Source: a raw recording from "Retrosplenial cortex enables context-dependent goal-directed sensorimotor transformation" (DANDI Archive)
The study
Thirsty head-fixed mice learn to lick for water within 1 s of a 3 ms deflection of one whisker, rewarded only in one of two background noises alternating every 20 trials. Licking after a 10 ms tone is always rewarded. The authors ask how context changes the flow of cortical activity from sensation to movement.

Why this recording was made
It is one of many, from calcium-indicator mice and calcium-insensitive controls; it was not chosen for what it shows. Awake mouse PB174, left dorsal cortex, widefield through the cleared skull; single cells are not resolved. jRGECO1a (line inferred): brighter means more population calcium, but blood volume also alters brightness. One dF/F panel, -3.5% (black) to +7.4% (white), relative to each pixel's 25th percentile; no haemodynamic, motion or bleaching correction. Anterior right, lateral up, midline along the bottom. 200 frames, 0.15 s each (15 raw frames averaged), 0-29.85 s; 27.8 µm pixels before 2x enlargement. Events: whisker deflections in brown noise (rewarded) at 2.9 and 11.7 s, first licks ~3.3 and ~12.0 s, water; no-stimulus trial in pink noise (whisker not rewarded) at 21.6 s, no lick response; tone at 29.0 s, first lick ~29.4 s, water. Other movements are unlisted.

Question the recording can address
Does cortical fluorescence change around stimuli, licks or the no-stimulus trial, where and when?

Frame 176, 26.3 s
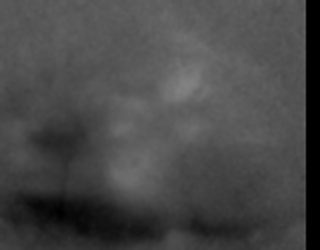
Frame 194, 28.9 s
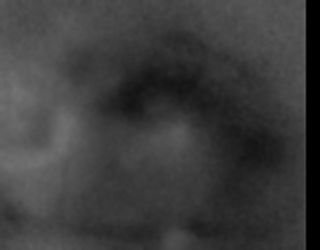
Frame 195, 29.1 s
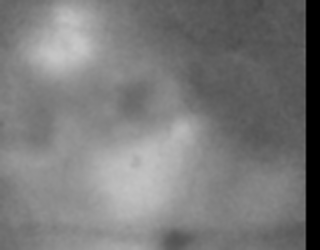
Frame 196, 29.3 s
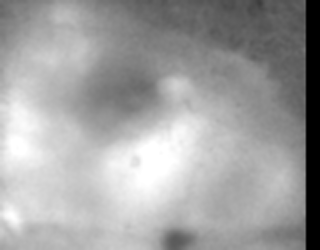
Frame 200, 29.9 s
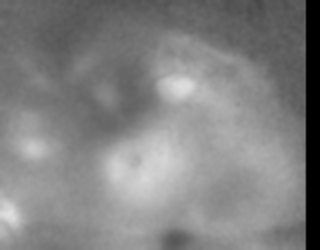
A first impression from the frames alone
Visual cortex alternates between silence and recovery on successive frames. Seen: probable visual cortex switches between at or below the display floor and near reference at 24.6-25.1 s and again at 26.9-27.9 s, while most other cortex changes little. At 24.6 s the silence has two dark centres, one in visual cortex and one more medial. Known: a few-hertz rhythm sampled every 0.15 s can alias into frame-to-frame alternation, and blood volume rarely changes this fast. Inference: a rhythmic thalamocortical state, perhaps of quiet wakefulness. Both episodes fall in the long stretch without a listed stimulus or lick. The true rate cannot be read here.

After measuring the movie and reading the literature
Visual cortex flickers off and on while waiting
Between trials, the back of a waiting mouse's cortex (probably visual cortex plus a strip near the midline) twice flickered between much dimmer than usual and near-normal about every 0.3 seconds, and two of four other calcium-indicator mice showed a similar episode; it may be a known resting rhythm, but a regular rhythm was not proven.

What cannot be shown here comes first. The cause is untested: there is no pupil, face, thalamic or reference-light signal. The tests for a regular rhythm were mixed to negative.

The observation stands. Between the no-stimulus trial and the tone, the posterior cortex of this waiting mouse jumped twice between deep darkening and near-reference brightness. In frames 165-168 the probable visual region reads -3.4, +0.7, -3.5 and +1.5%; frames 180-185 alternate again. Up to 44% of a posterior box sits on the display floor in one frame and almost none in the next, so "silence" is partly the floor.

It is local and not optical. Fast change triples in the visual region and rises 2.5-fold in a posteromedial strip; the listed retrosplenial, barrel and anterolateral motor sites do not change and the outside-brain signal is flat. The pattern lacks the fine edges expected of movement. Other cortex is not idle: frame 180 darkens widely and barrel and tongue-jaw cortex swing slowly.

One fixed criterion was then applied to every movie. Fast alternation in the visual region passes in PB173 and, more weakly, in PB178, which I had first missed; not in PB175, the same mouse's other clip or the tdTomato clip. That is 3 of 4 calcium mice and 0 of 1 control mice. PB173's map matches this one (r 0.94). In PB178 the swings fall within a broader darkening and fail a stricter threshold.

Is it a rhythm? Power peaks near 3 Hz and sinusoids fit single bouts. But each has two or three cycles, the run length is ordinary (p=0.27), shuffling frame order in the first bout gives visual scores as high (p=0.57 or 0.27), and phase is not kept across bouts. Medial order tests favour alternation in bout 1 and PB173 (p=0.010-0.026), less in bout 2 (0.06-0.09). Phase surrogates pass even in control regions, so they are not evidence of rhythm.

Averaging can disguise the rate: 3.3 and 10 Hz look alike, while 5 Hz would appear at 1.67 Hz. It cannot create local swings from none.

I favour, at about 60%, a brief awake visual-cortex rhythm; irregular local down-states are next at 30%. The nearest paper opened reports 5 Hz voltage bouts in visual cortex with retrosplenial partners; another tracks 3-6 Hz calcium in task mice. Left as new is only this calcium view in waiting task mice. Passages returned from the source paper do not describe it. Spectra of the 10 ms frames across sessions and controls, aligned to face video, would decide.

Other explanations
1) Irregular, brief local down-states rather than a rhythm (about 30%). For: the rhythm tests above; dark stretch at 177-179; isolated dip in PB174's other movie; PB178's swings ride on a broader darkening. Against: power near 3 Hz, medial order permutation p=0.010-0.026 in bout 1 and PB173. Needs the 10 ms frames.
2) Blood volume, including aliased heartbeat (about 4%). A 10 Hz pulse would appear at 3.33 Hz with gain 0.21, so several % here would need far larger raw swings. tdTomato shows no run, and its fast variance is vessel- and edge-shaped; but its visual trace does jump up to about 4% around licking, and it is one clip.
3) Motion, illumination or splicing (about 2%). Outside-brain RMS 0.04; fine-scale residual 0.086 vs 0.076 while the smooth part is 1.76 vs 0.55. Against this dismissal: registration returned -1.8 px at frame 166 (unreliable on dF/F images); it was about 0 at 183-184.
4) Eye movement, blink or visual input (about 4%): untested.
Spike-wave discharge: stargazer V1 is suppressed in 5-9 Hz seizures; no evidence for it here, cannot be excluded without EEG.

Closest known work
Nearest opened: PMC12894671: awake mouse widefield voltage imaging; spontaneous and evoked 5 Hz bouts in V1, with similar co-occurring oscillations in retrosplenial cortex only; spontaneous bouts median 480 ms after 5-HT2A agonist. Same: place, two-part footprint, bout length, rate class. Differs: voltage not calcium, untrained mice, about 5 Hz rather than an apparent 3 Hz; the RSC passages read concern mainly evoked bouts. Left as new: only the calcium view of deep dips in waiting task mice, in 3 of 4 mice.
PMC7758730 (opened): widefield GCaMP 3-6 Hz power in task mice, including V1 and posterior RSC, higher before misses; up to 81% local by muscimol; haemodynamically corrected. Same: calcium, task, band. Differs: state effect global and strongest in somatomotor cortex; the passages read do not describe single bouts.
PMC8018737 (abstract only): familiar stimuli induce 5 Hz oscillations in awake V1.
PMC8815448 (Nestvogel & McCormick 2022) and PMC5444194 (Einstein 2017): tried, not in the open collection; known only through PMC12894671 for 3-5 Hz V1 activity and visual thalamus.
PMC5955878 (opened): V1 calcium suppression in stargazer absence seizures.
PMC9876570 (abstract only): deactivation after awake ripples, especially agranular retrosplenial cortex.
PMC6181368 (opened): indicator kinetics.

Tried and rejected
Global flicker, splicing or lamp change (outside-brain signal flat). Motion as main cause (smooth, not edge-like). A continuous 3 Hz oscillation across 24-28 s (R2 0.16; order p=0.94). Retrosplenial involvement at the listed position (no increase). Phase-surrogate significance as proof of rhythm (non-specific). My earlier statement that PB178 has no comparable episode (wrong).
Could processing make it? Averaging 15 frames and sampling at 6.67 Hz can change the apparent rate: true 3.3, 3.6, 4 and 10 Hz appear at 3.3, 3.07, 2.67 and 3.33 Hz with gains 0.64, 0.58, 0.50 and 0.21. It cannot create local swings from none. The per-pixel 25th-percentile baseline shifts levels but not steps; the display floor hides dip depth and makes frames look fully silent. No projection was used. The 30 s excerpt prevents a rate of occurrence. Searches: checks.

